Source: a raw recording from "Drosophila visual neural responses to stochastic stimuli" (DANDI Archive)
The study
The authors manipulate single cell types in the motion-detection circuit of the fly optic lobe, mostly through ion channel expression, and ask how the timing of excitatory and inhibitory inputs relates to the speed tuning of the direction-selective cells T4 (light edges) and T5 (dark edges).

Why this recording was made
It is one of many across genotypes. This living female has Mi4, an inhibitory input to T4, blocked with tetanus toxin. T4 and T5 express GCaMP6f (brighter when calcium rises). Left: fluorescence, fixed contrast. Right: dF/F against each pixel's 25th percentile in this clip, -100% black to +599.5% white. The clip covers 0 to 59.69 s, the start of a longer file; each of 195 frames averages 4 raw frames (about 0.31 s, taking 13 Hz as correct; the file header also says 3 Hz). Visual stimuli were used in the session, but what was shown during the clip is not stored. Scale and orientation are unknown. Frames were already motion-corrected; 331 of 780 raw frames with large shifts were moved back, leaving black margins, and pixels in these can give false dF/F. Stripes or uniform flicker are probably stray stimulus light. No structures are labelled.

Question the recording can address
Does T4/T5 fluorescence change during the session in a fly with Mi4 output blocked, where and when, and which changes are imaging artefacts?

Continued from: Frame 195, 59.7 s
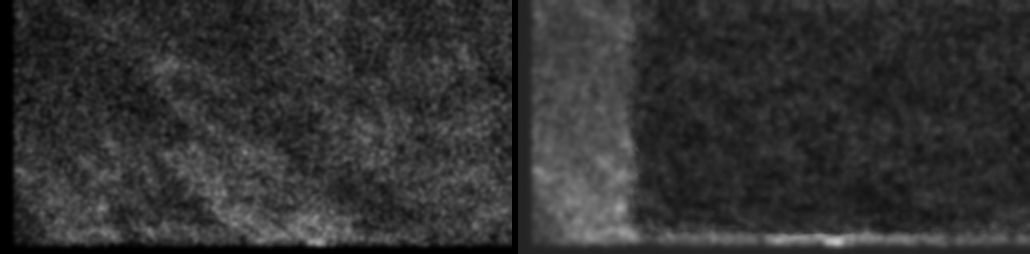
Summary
T4 and T5 compute motion direction for light and dark edges by comparing inputs with different timing. Tetanus toxin should remove Mi4's inhibition of T4, while GCaMP6f reports calcium in both types together. In this clip the arbor is mostly at rest, with faint oblique neurites and low, even dF/F (15–22, 27–32, 36–44 and 49–60 s). Four brief local responses interrupt it, each moving through the arbor. The first involves a strand, mottled patches and then short processes at 11.7–14.2 s. The second runs from a thick oblique bundle at 23.4 s to spots on the opposite side at 25.2 s. The third starts on that opposite side at 32.9 s and reaches the far strip by 34.5 s. The fourth begins there again at 45.8 s and ends in the bundle at 47.7–48.0 s, then decays over about a second. Resting strands largely remain in view during these bursts. Two other episodes, with bright spots at 2.5–4.9 and 10.5–11.4 s, differ: the resting strands disappear, so the plane itself moved. No sustained or population-wide calcium rise is evident.

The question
Yes, T4/T5 fluorescence changes. The bursts at 11.7–14.2, 23.1–25.5, 32.9–35.1 and 45.8–48.3 s are most likely calcium: the fine pattern of the surrounding tissue stays largely intact while active sites shift in order, and raw fluorescence roughly doubles in places. Other flies of this study support this. A control imaged in a steady plane shows similar moving patches at closely matching times, and another Mi4-blocked fly agrees more loosely, which suggests a shared stimulus. The spots at 2.5–4.9 and 10.5–11.4 s, and probably those at 14.5–14.8 and 52.6–53.8 s, are focus changes. The side strip's constant high dF/F and the edge lines are baseline errors from blank margins, although the cluster inside the strip does brighten in raw fluorescence at 12.3, 34.5 and 46.2 s. Black regions are unscanned. The effect of Mi4 block on tuning cannot be judged without stimulus times and a comparison of many flies.

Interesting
1. The second and fourth bursts cross the arbor in opposite orders: the bundle leads at 23.4 s but comes last at 47.7 s. Stimuli moving in opposite directions over a retinotopic array would do this, yet each T4/T5 subtype signals mainly one direction and projects to its own lobula plate layer (PMC7069908), so different subtypes may be active each time, or null-direction responses may have grown after Mi4 block. The order is fairly certain, the cause a guess. Aligning stimulus logs with lobula plate layers and with control flies would test it.

2. The tissue is pushed fully to one side of the field only during the first three bursts, while jumps the other way occur throughout. The fly may be reacting to the stimulus, for example by attempting to turn or moving its legs, or part of the shift may come from motion correction during bright events. Confidence is moderate for the coincidence and low for the cause. A camera on the fly, synchronised with imaging, would separate these.

3. The arbor shows local responses but no obvious tonic calcium rise despite Mi4 block. CT1 and C3 also give GABAergic input to the same base of the T4 dendrite (PMC6338461), and may suffice at rest; blocking C2 and C3 raises null-direction responses in other work (PMC13211874). Confidence is low because dF/F baselines are relative. Comparing resting GCaMP-to-red ratios and moving-edge responses with inactive-toxin controls would test it.

